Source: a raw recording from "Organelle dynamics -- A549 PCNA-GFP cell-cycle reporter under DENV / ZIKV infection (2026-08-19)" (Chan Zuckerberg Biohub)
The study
Live A549 human lung adenocarcinoma cells, endogenously tagged with PCNA-GFP, were left uninfected (well B2) or infected at MOI 5 with dengue (B3) or Zika virus (B4), with 25 fields per condition and 70,000 cells seeded per well. They were imaged in 3D on the mantis label-free and light-sheet microscope.

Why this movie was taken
It is one dengue field from this collection, made to follow a cell-cycle marker during infection; it was not chosen for what it shows and may be uneventful. Left: PCNA-GFP (white), a reporter of DNA replication foci in S phase. Right: label-free phase of the same field, one plane. There are 67 frames, 30 min apart, from 5 to 38 h after infection; virus was added before filming. Scale 0.227 µm per pixel. No channel reports which cells are infected. Fluorescence is a projection that may not span the full cell depth, shown at gamma 0.55 with fixed contrast; the brightest parts can saturate. Bleaching, drift and focus are uncorrected. Fields of one well may overlap, so they are not independent replicates.

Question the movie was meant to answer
Do the PCNA signal, its pattern, and the cells' shape and division change over time after exposure to dengue virus, and if so when and in which cells?

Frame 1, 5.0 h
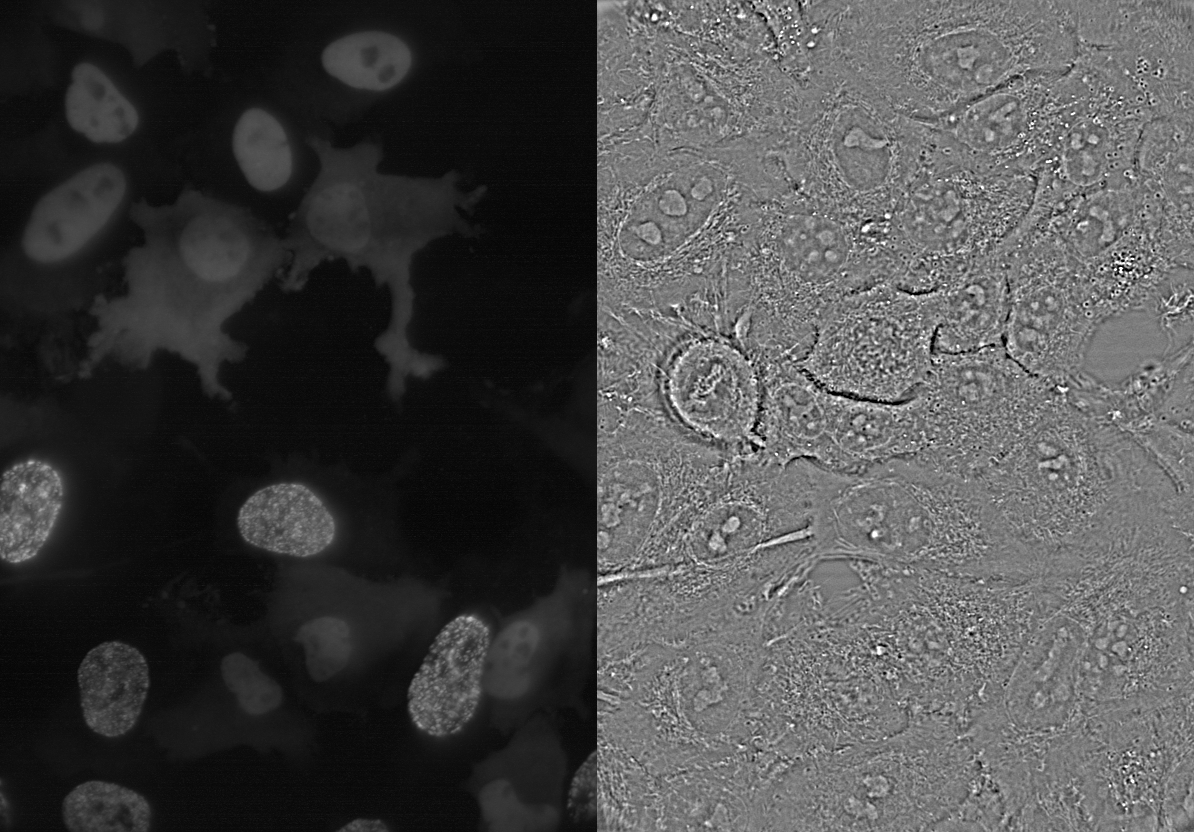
These A549 cells are an asynchronously cycling epithelial layer in which PCNA-GFP reports DNA synthesis. PCNA is the sliding clamp that tethers polymerases to DNA: it is diffuse in the nucleus outside S phase and gathers into foci where replication forks cluster. Dengue, by contrast, copies its RNA on ER membranes in the cytoplasm, so any effect on PCNA would probably be indirect, through stress, checkpoint or innate responses. The experiment asks whether exposure alters S-phase progression, division or survival.

At 5 h the cells are still cycling, at mixed stages. Several nuclei in the lower half are in S phase, packed with many fine foci that suggest early to mid S. The upper nuclei carry smooth PCNA that spares the nucleoli, consistent with G1 or G2. Two neighbouring cells hold much of their PCNA in the cytoplasm around fainter nuclei; they may be recent daughters still re-importing it, but low nuclear retention would look the same. Phase shows one rounded cell with a central bar, probably chromosomes at metaphase, yet it has little GFP. Many other nuclei seen in phase are also nearly dark, so the reporter follows only some cells.

The layer is spread, with no obvious widespread damage. Infection cannot be assigned to any cell, and 5 h is early in dengue's cycle.

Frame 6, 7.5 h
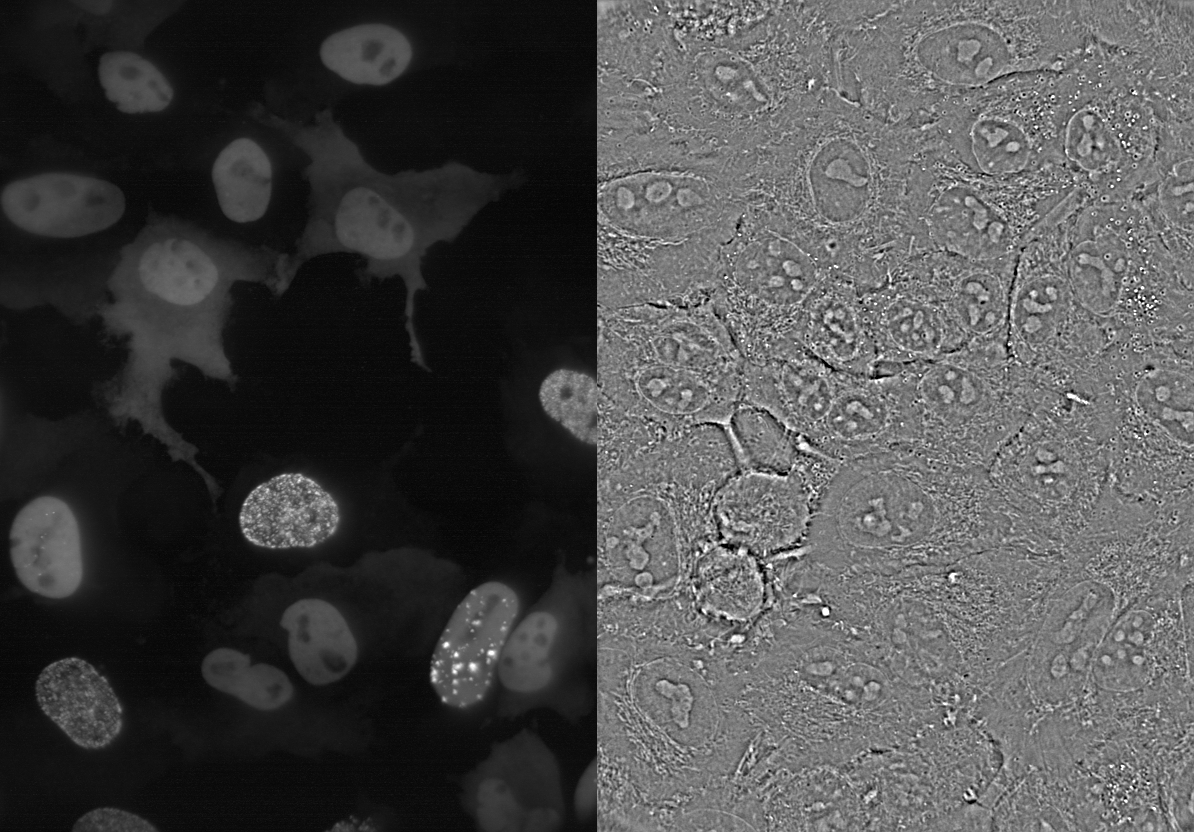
The reporter cells are moving forward through S phase and unlabelled neighbours are dividing, so the cycle is running despite virus exposure. In the nucleus at the left edge, fine PCNA foci coarsen into large, bright clusters by 6.5 h, then within half an hour disperse to a smooth nuclear pool with a few residual dots. This fits late-replicating heterochromatin finishing and the clamp unloading at entry to G2. A lower-right nucleus follows, with only a few large foci left at 7.5 h. The central nucleus sharpens its foci, while the lower-left one stays finely speckled, so they are at earlier stages.

The metaphase cell has split into two daughters with re-formed nucleoli, and a granular neighbour divided by 6.0 h. A third pair has just rounded apart.

The two cytoplasm-rich cells gained nuclear PCNA and clearer nucleolar shadows, supporting post-mitotic re-import, though their cytoplasm remains bright. No dengue effect is evident.

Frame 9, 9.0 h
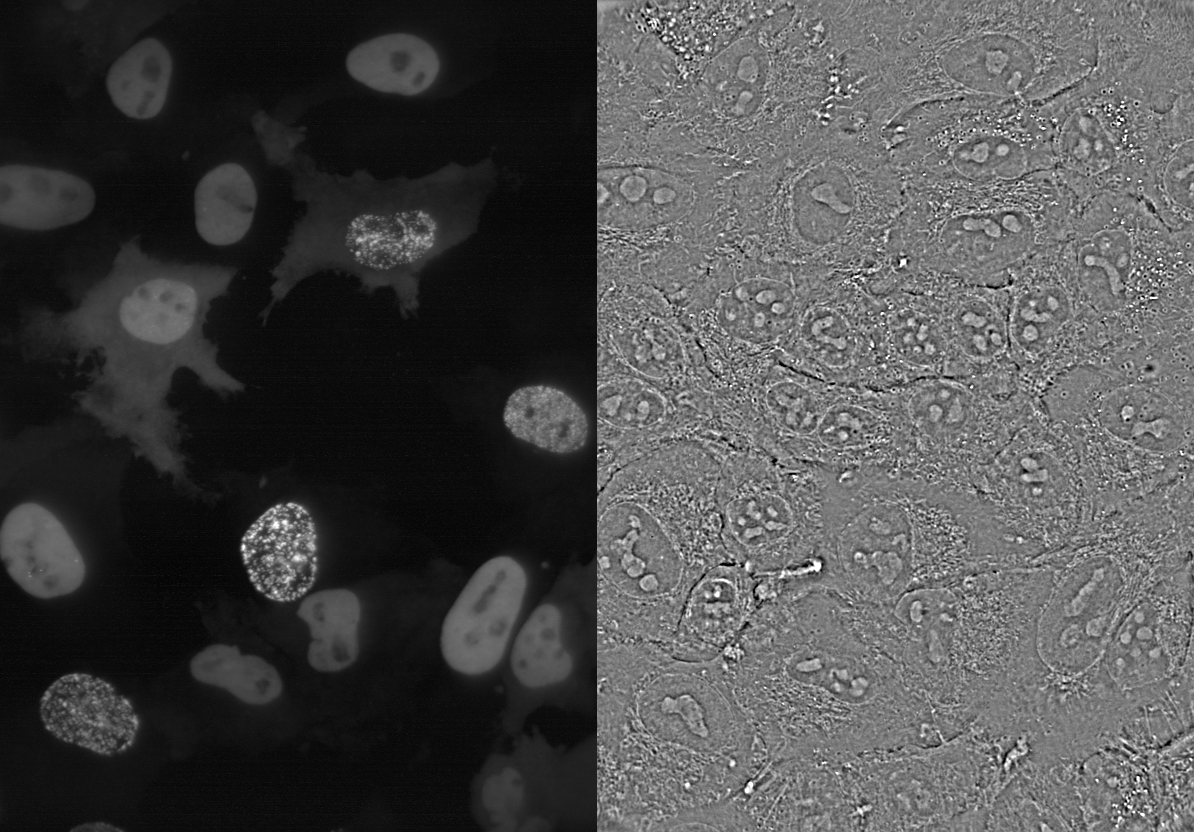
S phase is now starting in one cell while finishing in another, so origin firing and fork completion both continue at 9 h. The upper of the two cytoplasm-rich cells kept smooth nuclear PCNA through 7.5 h, showed its first faint dots at 8.0 h, and was packed with bright foci by 8.5 h that persist at 9.0 h, consistent with G1-to-S entry as clamps load onto newly fired origins. Its cytoplasm stays bright, so incomplete post-mitotic import no longer explains that pool well; low nuclear retention or excess PCNA seems likelier. Its similar-looking neighbour remains focus-free.

The lower-right nucleus went from large late-S clusters to a few dots by 8.0 h and an almost smooth pool by 9.0 h, repeating the rapid unloading expected at G2 entry. The central nucleus has gained coarser, brighter foci against a darker nucleoplasm, suggesting mid-to-late S. The lower-left nucleus is still finely speckled.

The last rounded pair has flattened, with nucleoli back by 8.5 h. No dengue effect on cycling is evident.

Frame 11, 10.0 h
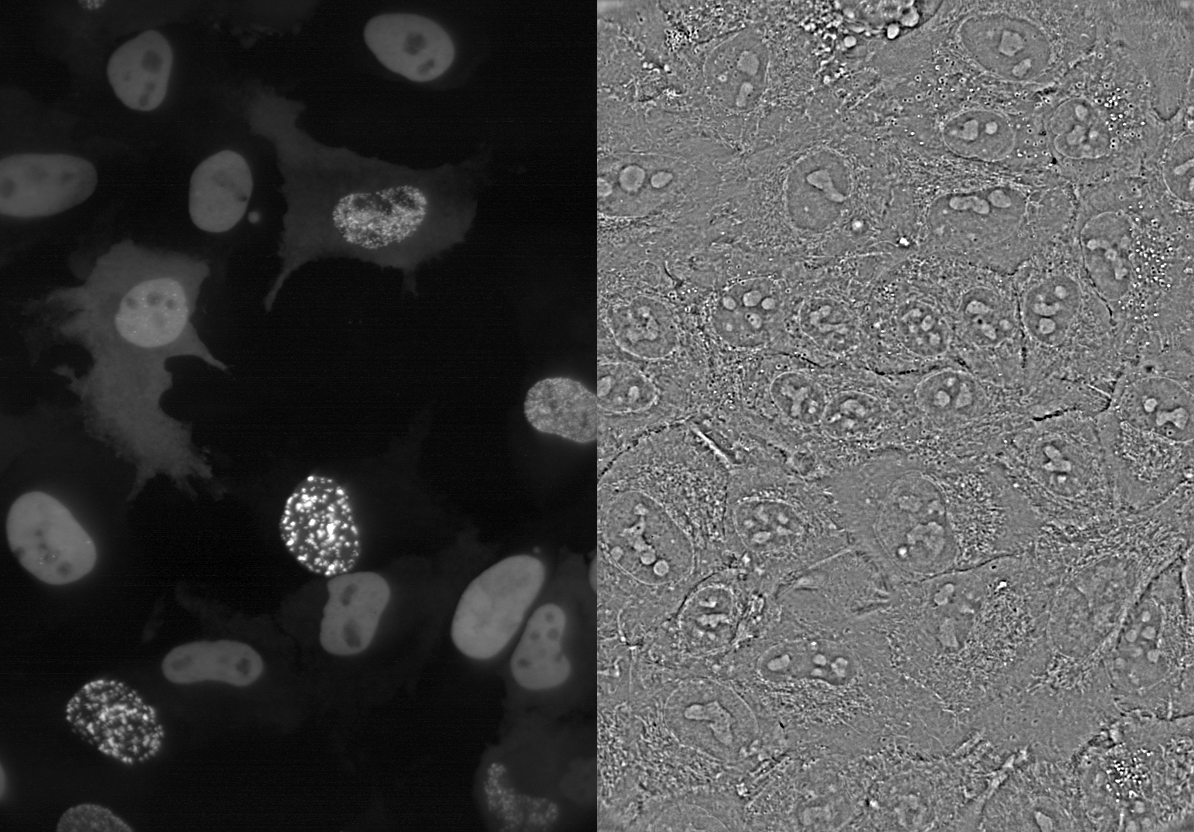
The cycle advances at both ends: one cell is probably entering mitosis while others move deeper into S phase. The large lower-right nucleus kept clear nucleolar shadows through 9.5 h, but by 10.0 h its PCNA is nearly even throughout and its nucleoli have faded in phase too. That fits nucleolar disassembly in late G2 or prophase, as rising CDK1 activity shuts off rRNA transcription, although a focus shift could contribute to the phase change. The nuclear PCNA boundary remains sharp, so the envelope seems intact.

The central nucleus has gathered its clamps into fewer, brighter foci against a darker nucleoplasm, and the lower-left one has finally turned from fine speckles to discrete larger foci, consistent with a shift toward later-replicating chromatin. A dim lower-right cell has gained foci in a previously smooth nucleus, suggesting S-phase entry. The focus-free cytoplasm-rich cell now shows a few faint dots, too little to call S-phase entry.

A cell at the upper edge is blebbing, but only its margin is in view, so mitotic blebbing and early death cannot be told apart.

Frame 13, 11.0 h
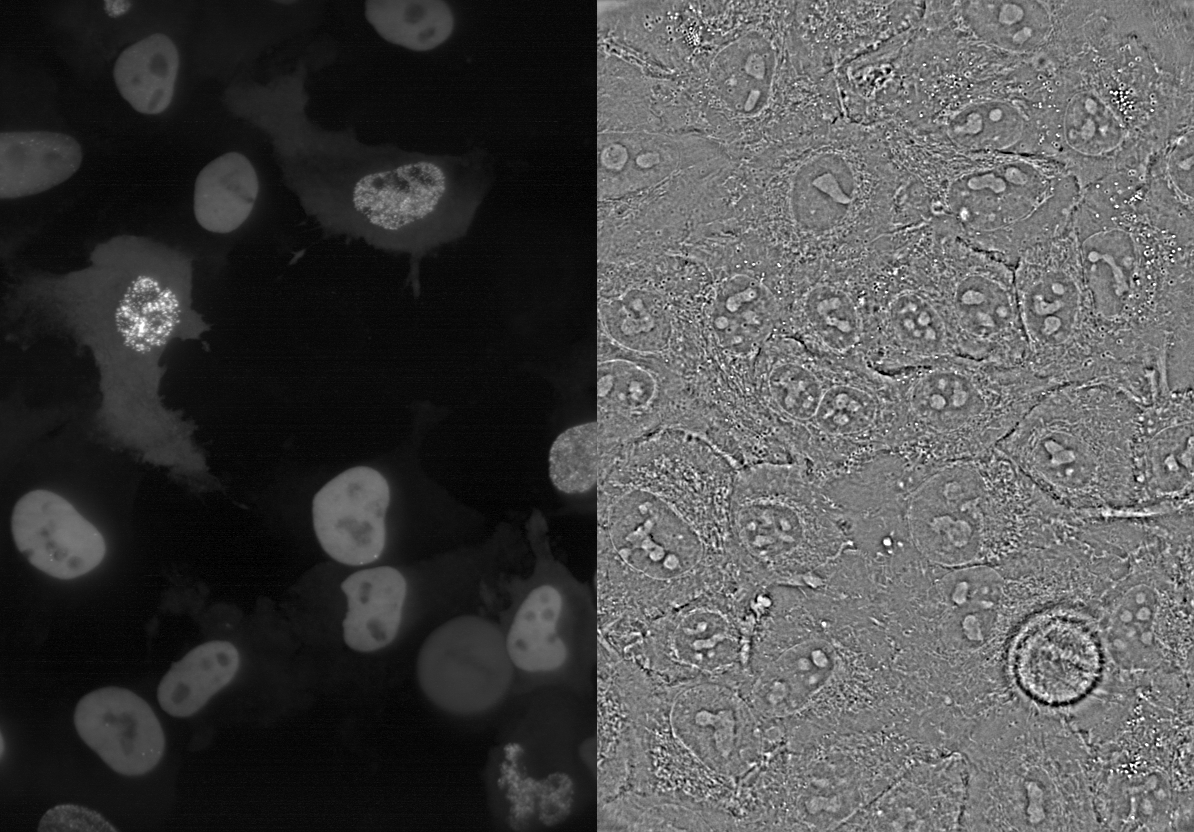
The predicted mitosis has happened. By 10.5 h the large lower-right cell's sharp nuclear boundary is gone and PCNA fills its retracting, spindle-shaped body. By 11.0 h it is a sphere crossed by a thin band that excludes PCNA and coincides with a bar in phase, probably chromosomes at a metaphase plate seen edge-on. Envelope breakdown releases the unbound clamp into the whole cell, which explains the dimmer, even signal. This supports the late G2/prophase reading at 10.0 h.

The central and lower-left nuclei both finish S phase: their bright foci vanish within one 30 min step, leaving a smooth pool and a few last dots that have mostly gone by 11.0 h, as the final forks finish and clamps unload.

The second cytoplasm-rich cell's faint dots at 10.0 h were probably early S phase after all, since foci fill its nucleus at 10.5 h and brighten by 11.0 h. It trails its neighbour by about two hours, as sisters might. No cell-cycle block is evident.

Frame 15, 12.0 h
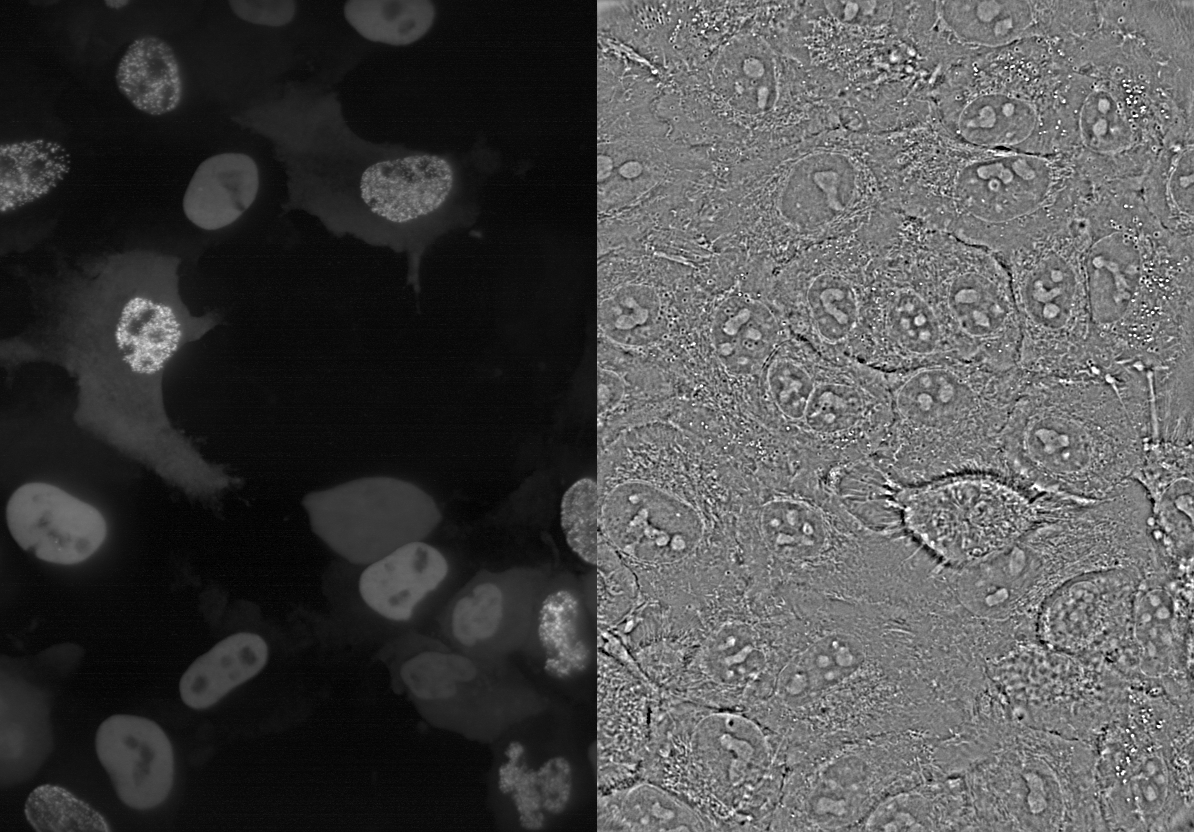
The cycle keeps turning over: one cell finishes mitosis, a second enters it and three start S phase. The metaphase cell at lower right has split by 11.5 h into two compact daughters with ruffled edges. By 12.0 h they are flattening, and each has a dim, lobed nucleus brighter than its cytoplasm. The rebuilt envelopes are probably re-importing PCNA, and the lack of foci fits early G1.

The central cell, which lost its last S-phase dots around 11.0 h, kept an intact nucleus at 11.5 h. By 12.0 h PCNA fills its retracting, spindle-shaped body, with retraction fibres in phase, as expected after envelope breakdown. Its G2 therefore lasted only about 1 to 1.5 h, arguing against a G2 checkpoint arrest in this cell.

Two upper-left nuclei and one beside the new daughters pass from smooth PCNA to many foci within an hour, consistent with clamp loading at newly fired origins. Infection remains unassigned, and no dengue effect is evident.

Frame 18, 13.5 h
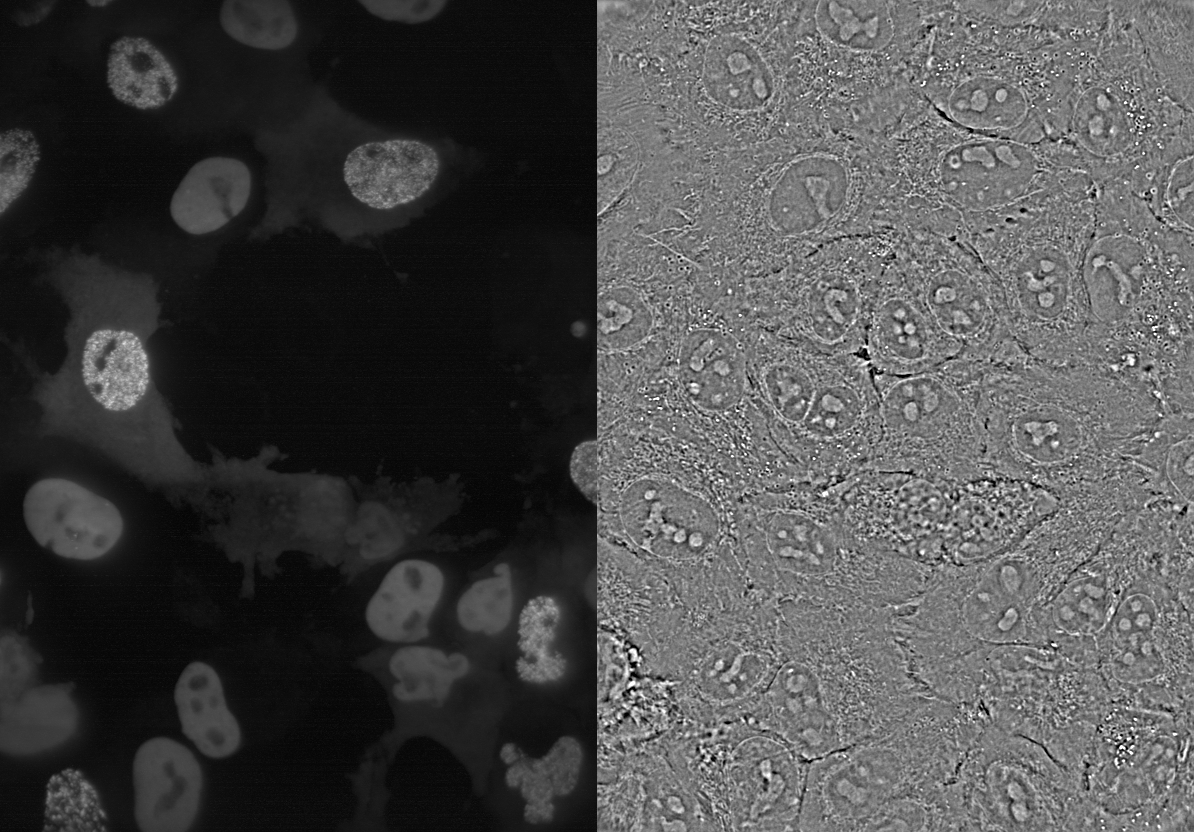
The central cell completes mitosis and its daughters move into G1. Between 12.0 and 12.5 h it splits into two blebbing bodies with PCNA still throughout. By 13.0 h they push out ruffled protrusions, and by 13.5 h they are flat, with faint nuclei just brighter than the thin cytoplasm. Cortical tension is probably relaxing and adhesions re-forming as rebuilt envelopes begin importing the clamp. Division came within an hour of its last intact nucleus, so no mitotic delay is seen. A rounded cell at the lower-left edge also spreads into two ruffled bodies, probably daughters.

The earlier lower-right daughters now have brighter, focus-free nuclei against dimmer cytoplasm, supporting re-import in G1. Both nuclei remain lobed, perhaps from uneven envelope reassembly.

The two cytoplasm-rich cells keep densely packed foci, so S phase continues. The budded nucleus at lower right also stays speckled, though its bright early foci have become finer and closer together as S phase proceeds. No dengue effect is evident.

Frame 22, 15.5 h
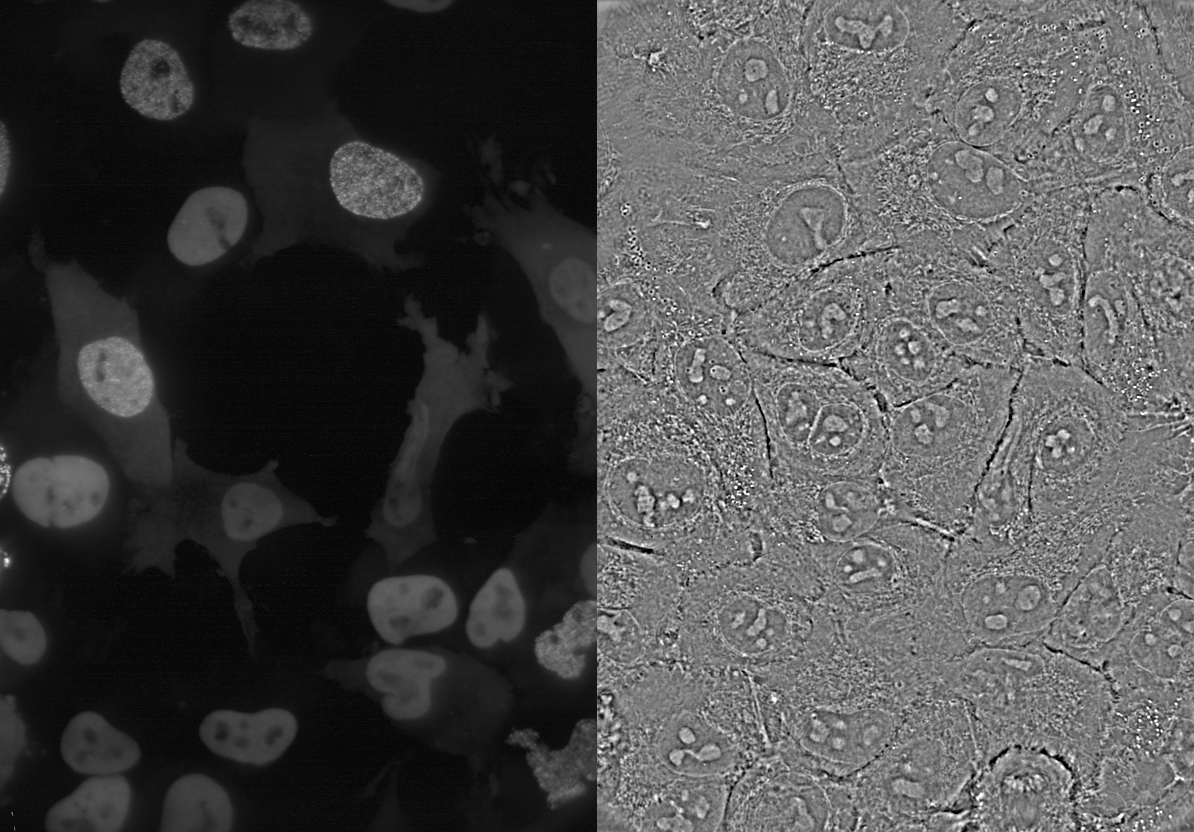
The central daughters are building G1 nuclei while their cell bodies separate. Between 14.0 and 15.5 h, PCNA becomes clearly concentrated in the left daughter's rounded nucleus and nucleoli reappear, as expected with envelope import and resumed rRNA transcription. Its sister sends a long ruffled protrusion between neighbours, and its nucleus is drawn into a narrow strip, probably squeezed by the crowded layer and cytoskeletal tension. The two lower-left bodies also regain distinct nuclei, one by 14.5 h and the other by 15.5 h, supporting their reading as daughters.

S phase still turns over. The uppermost nucleus gains foci from about 14.0 h, while a lower-left nucleus swaps coarse, late-S clusters at 14.5 h for a smooth pool with a few dots at 15.0 h, the normal last step before G2. The budded nucleus remains speckled, so it is still replicating.

An unlabelled cell at the lower edge rounds up with a metaphase-like bar at 15.5 h. Mitotic entry therefore continues, with no clear dengue effect.

